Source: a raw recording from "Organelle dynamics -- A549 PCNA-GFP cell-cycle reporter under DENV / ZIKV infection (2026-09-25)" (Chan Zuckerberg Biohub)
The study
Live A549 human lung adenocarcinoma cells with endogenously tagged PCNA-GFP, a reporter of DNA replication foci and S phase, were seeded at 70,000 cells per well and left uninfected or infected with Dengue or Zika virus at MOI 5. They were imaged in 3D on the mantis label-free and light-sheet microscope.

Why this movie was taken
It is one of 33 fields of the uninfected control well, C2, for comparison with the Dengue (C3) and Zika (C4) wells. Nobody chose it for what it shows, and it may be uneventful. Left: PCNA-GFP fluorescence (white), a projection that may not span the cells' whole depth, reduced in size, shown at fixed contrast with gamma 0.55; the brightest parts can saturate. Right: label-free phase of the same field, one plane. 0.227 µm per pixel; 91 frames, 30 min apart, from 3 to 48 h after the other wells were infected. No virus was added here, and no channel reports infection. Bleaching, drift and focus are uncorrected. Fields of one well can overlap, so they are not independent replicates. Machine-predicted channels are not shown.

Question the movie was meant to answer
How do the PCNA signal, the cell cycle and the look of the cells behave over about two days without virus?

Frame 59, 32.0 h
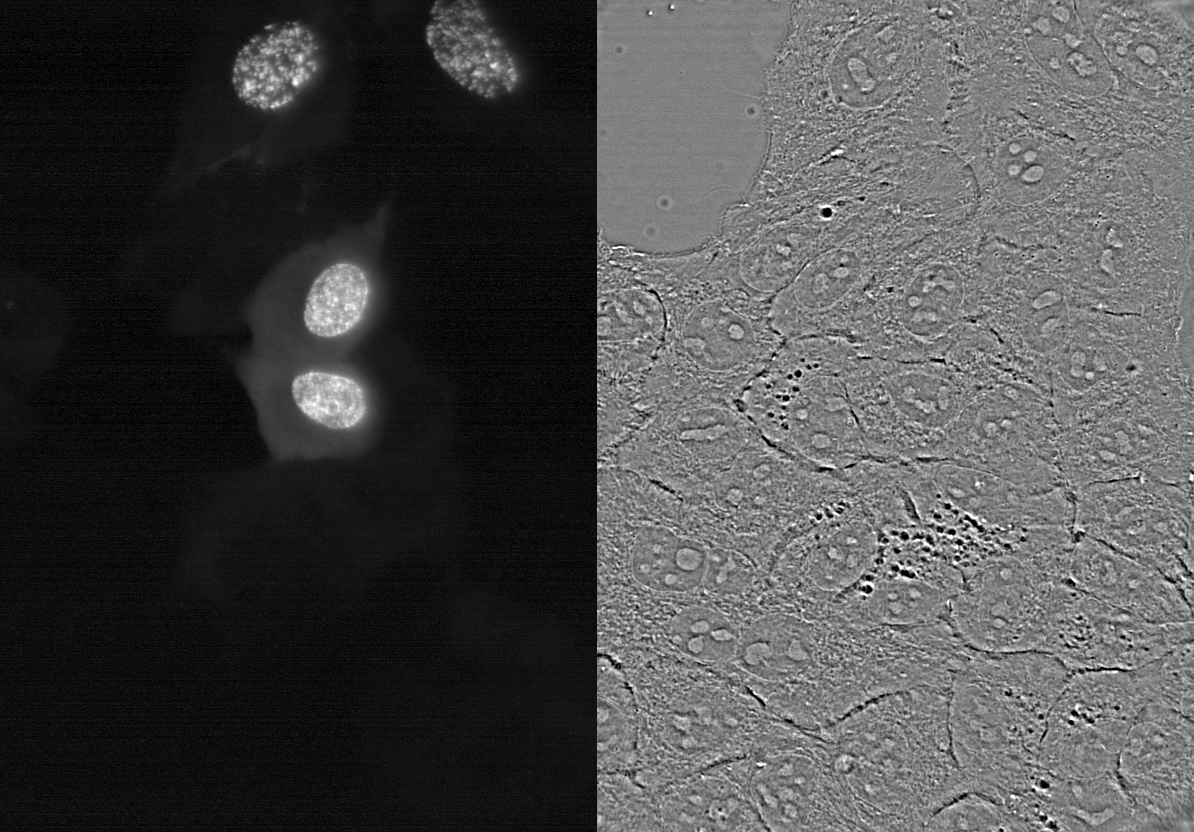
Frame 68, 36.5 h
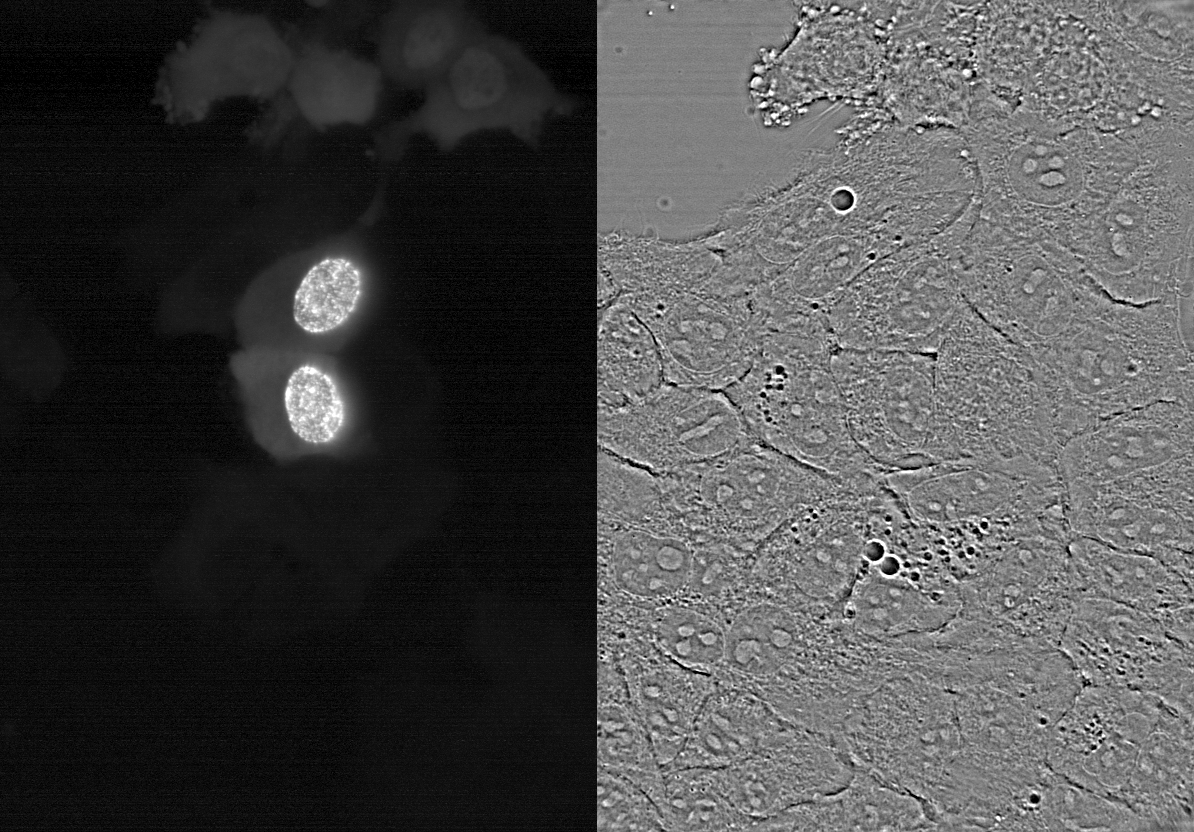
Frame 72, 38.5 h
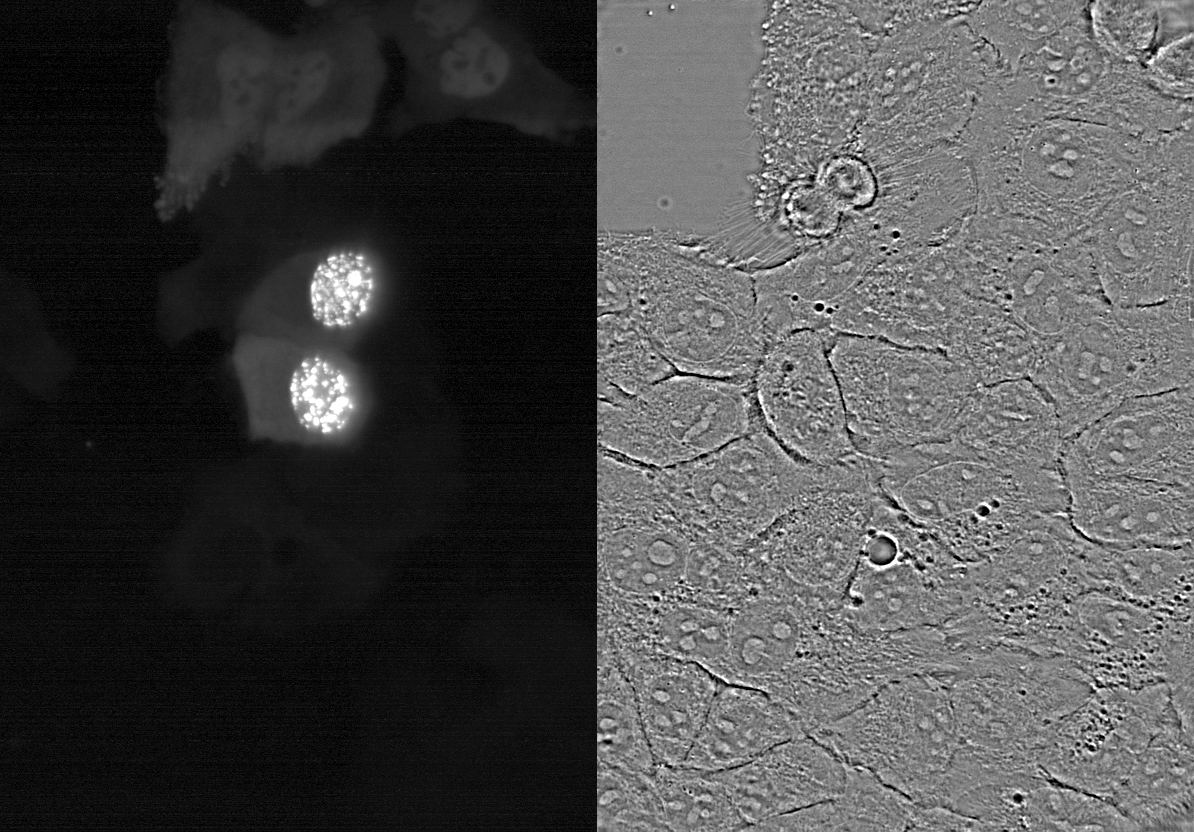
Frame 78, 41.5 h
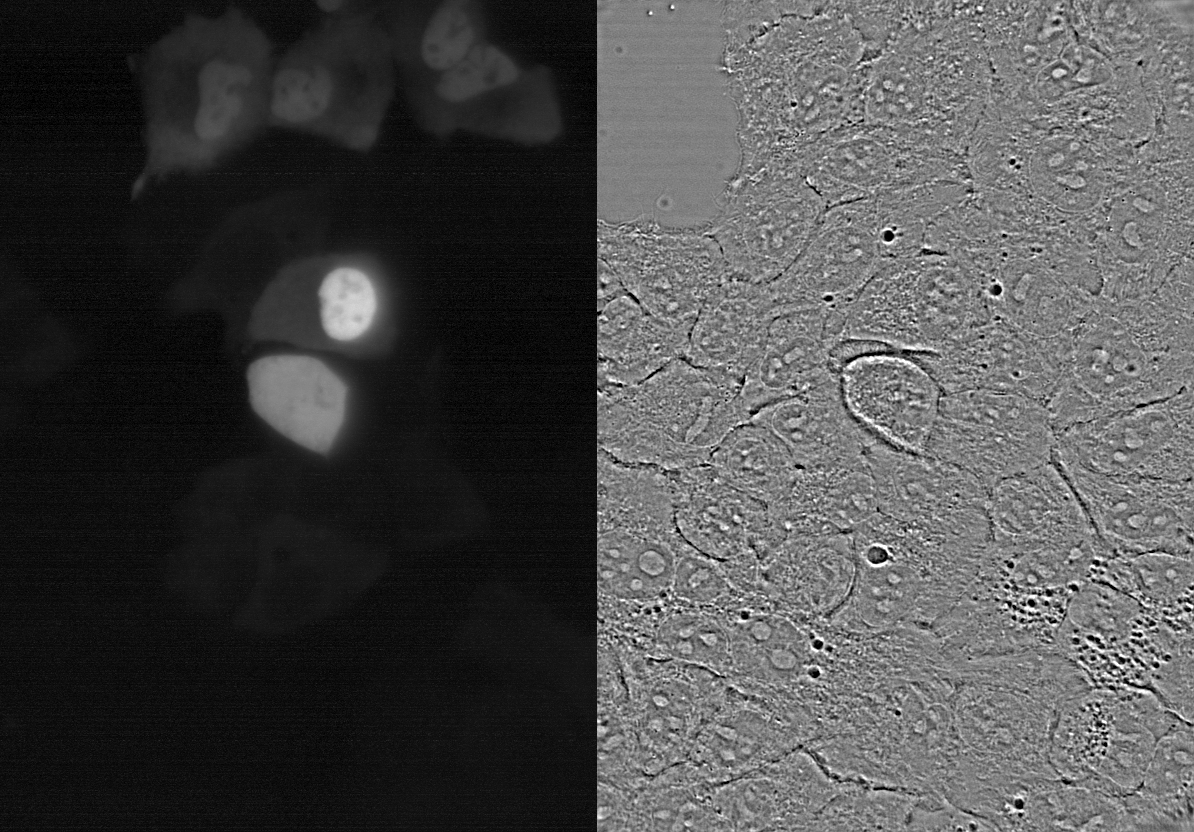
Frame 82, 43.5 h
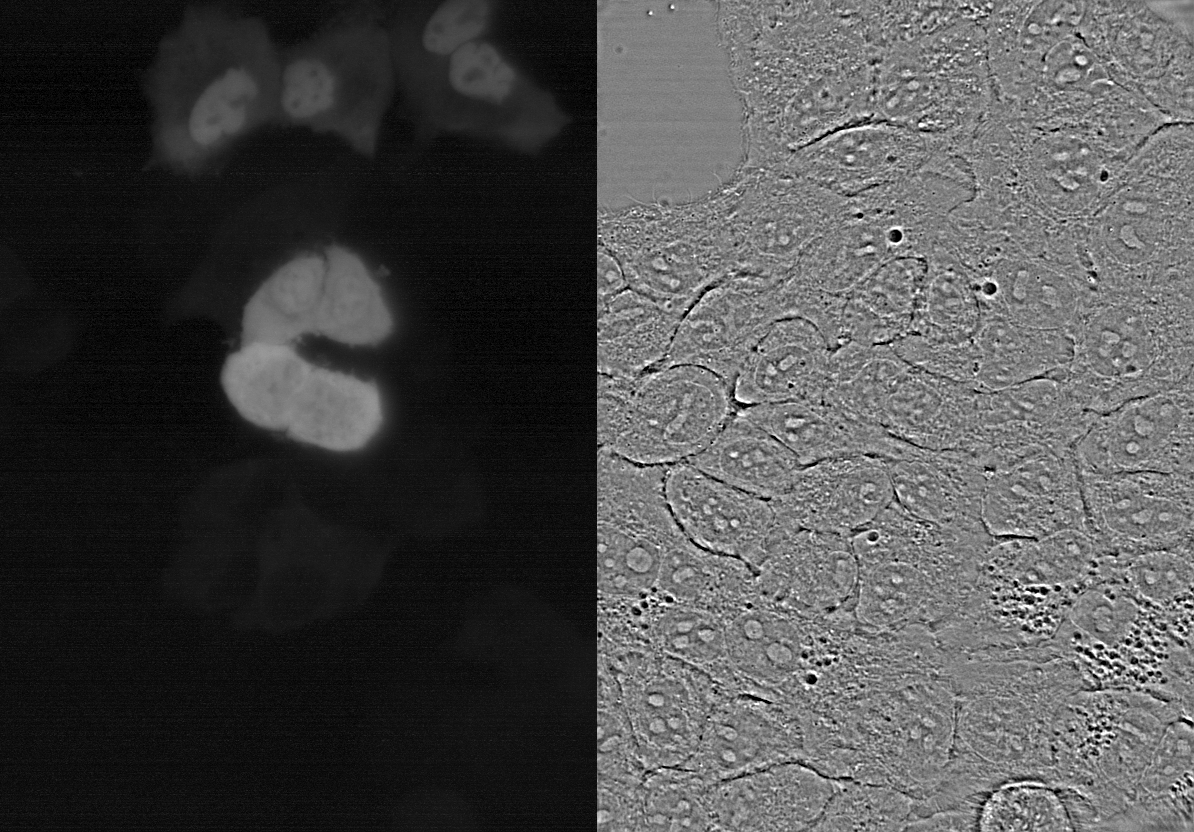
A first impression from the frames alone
Large dark bodies grow over hours and vanish as their cell rounds. Seen: a single body in the free-edge cell enlarges steadily from 32 to 37.5 h and is gone when that cell cleaves at 38.5 h. A second cell's two bodies enlarge from about 41.5 to 47 h and nearly vanish by 48 h, just as a sharply curved border appears around that cell. Inference: vacuoles may swell before mitosis and then collapse, exocytose or fragment as the cell rounds. If so, this would be a cell-cycle-linked vacuole behaviour rather than random stress. Only the first cell was seen to divide.

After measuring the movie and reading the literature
Some cell vacuoles disappear at division, others do not
In uninfected lung cancer cells, large dark bubbles that had swollen over hours were gone from both daughters after 3 of 9 divisions that could be judged, came back in view afterwards in the other 6, and a few also vanished in cells that were not dividing.

The claim that large vacuoles vanish when their cell rounds does not hold as a rule. Of nine divisions that could be judged in five control fields, three lost their body with no comparable one seen again, and six showed bodies again afterwards. A test of focus needs the archived 3D stack and could not be run.

What is seen is clear. In the free-edge cell a dark body grew from about 1.1 um at 29.5 h to 3.9 um at 37 h, was 3.3 um at 38 h beside a nucleus that already looked mitotic, and was not identifiable at 38.5 h in the cleaving cell. Its daughters showed only blobs of 1.1-1.8 um. The second cell's bodies reached about 3 um; at 48 h, the last frame, smaller bodies up to 2.2 um remained beside the curved border, so this case is unfinished. A third cell, missed earlier, lost a 2.4 um body at 46 h as it rounded. A fourth, in field 0080, lost a 2.6 um body at f44.

Against a rule, cells in field 0083 kept vacuoles through four roundings and a cell in 0080 through one. Another in 0080 lost a 2.8 um body on rounding, but smaller ones were visible two hours later. Several of these bodies were invisible in the rounded frame and then came back, so the single phase plane can produce the reported disappearance. The fluorescence projection plays no part in this measurement.

Abrupt loss also happens without division. A repeat test over 886 body sightings flagged 36 episodes; most were movement, fusion, slow shrinkage or a fixed speck, but about three or four were sudden losses in cells that did not round. That test misses very large bodies, including the first cell's, so it gives only a rough background. Swelling is not special to cells about to divide either: in an interphase cell two bodies fused and the product shrank over about 4.5 h.

The bodies are probably watery vacuoles, because they are dark where nucleoli are bright, but no dye shows this. How they are lost is untested. Early-mitotic lysosomal exocytosis (PMC9090323) and near-random partitioning of endolysosomes (PMC8414588) could give the two fates; reduced recycling until anaphase (PMC2198941) and larger mitotic lysosomes (PMC8909281) speak against simple early emptying. What may be new is the direct following of single vacuoles to both fates. The three losses had one dominant body and the clear retentions had clusters, but that split was noticed afterwards, in one well.

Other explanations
1) Out of plane, about 30%: one phase plane only. Proven to happen: in 0080 a cluster is invisible at f52 and back at f53-54; in 0083 a body of up to 4.6 um is missing at f56 and back at f57-58; in 0080 G a body of 2.8 um is missing from f54 and bodies of about 1.9 um are seen at f58-59. Against as a full account: E not back in 4 h, A not back in the frames checked (3-6 h); C followed for only 2 h.
2) Ordinary turnover that happens to fall at division, about 20%: abrupt interphase losses do occur, e.g. main f64 (879,386), field 0045 f25 (725,558) and f81 (1123,182). Their bodies were about 1.9 um, smaller than the 2.4-3.3 um of A, C and E at last sighting.
3) Passage into a neighbour, or wrong assignment of a body to a cell: not excluded; weakest assignment is E, whose cell retracts from under the body at f44.
4) Lipid droplets: unlikely from contrast sign and fusion; not tested.
5) Fixed specks: one at about (1131,366) recurs in 0080 and 0355 and triggered false flags; it is not any of the bodies reported.

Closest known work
Nearest opened: PMC9090323 (passages read): lysosomal exocytosis rises in early mitosis in suspension L1210 cells. Same: timing and a possible route for loss. Differs: measured as mass and surface LAMP-1, no individual large vacuoles.
PMC8414588 (passages read): review; near-random partitioning of endolysosomes and exocytosis at the furrow. Fits the retained cases.
PMC8909281 (passages read): lysosomes larger and less acidic in mitotic U2OS; against shrinkage if these are lysosomes.
PMC2198941 (passages read): membrane recycling falls at prophase, endosomal membrane accumulates, recycling resumes from anaphase; against exocytosis before metaphase, allows it at exit.
PMC9267113 (passages read): drug-induced macropinosome vacuoles in A549; same line, the passages read do not treat division.
PMC11599563 (word search only, no match for mitosis or division): vacuoles growing over hours after hypotonic stress (abstract).
PMC9203271 (search abstract only): macropinosome shrinkage by ion exit.
Left as new: following single large vacuoles in unstained A549 through division and finding both fates. The search was limited.

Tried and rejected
Tests the claim needs: (1) 3D phase through rounding: cannot be run, one plane only. (2) Absence after daughters flatten: run, 3 of 9. (3) Rate of abrupt loss without rounding: first version (12 candidates in 845 body-frames) missed all main-field division losses and flagged a live body, so it is discarded. A repeat with another detector first gave no output, then ran: it follows C, E and G correctly but loses body A from f67 because A is too large, and dates that loss too early; its sizes are coarse steps. (4) Dyes for fluid, lysosome and lipid: cannot be run.
Other limits: tracks in checks drop the largest shaded bodies; a check boxes were placed by eye, can include neighbours, and its sizes for A before division are invalid (a check used). In a check the frame numbers in the F and G labels are swapped: F rounds at f52, G at f54. Left out of the 9: B (movie ends), field 0045 f16 (1.8-2.3 um before, 1.4-2.1 after, neighbours in box), and a main-field cluster near (993,508) lost at f74 as a cell rounds (ownership unclear). The bold first version, which counted G as a loss, is withdrawn.

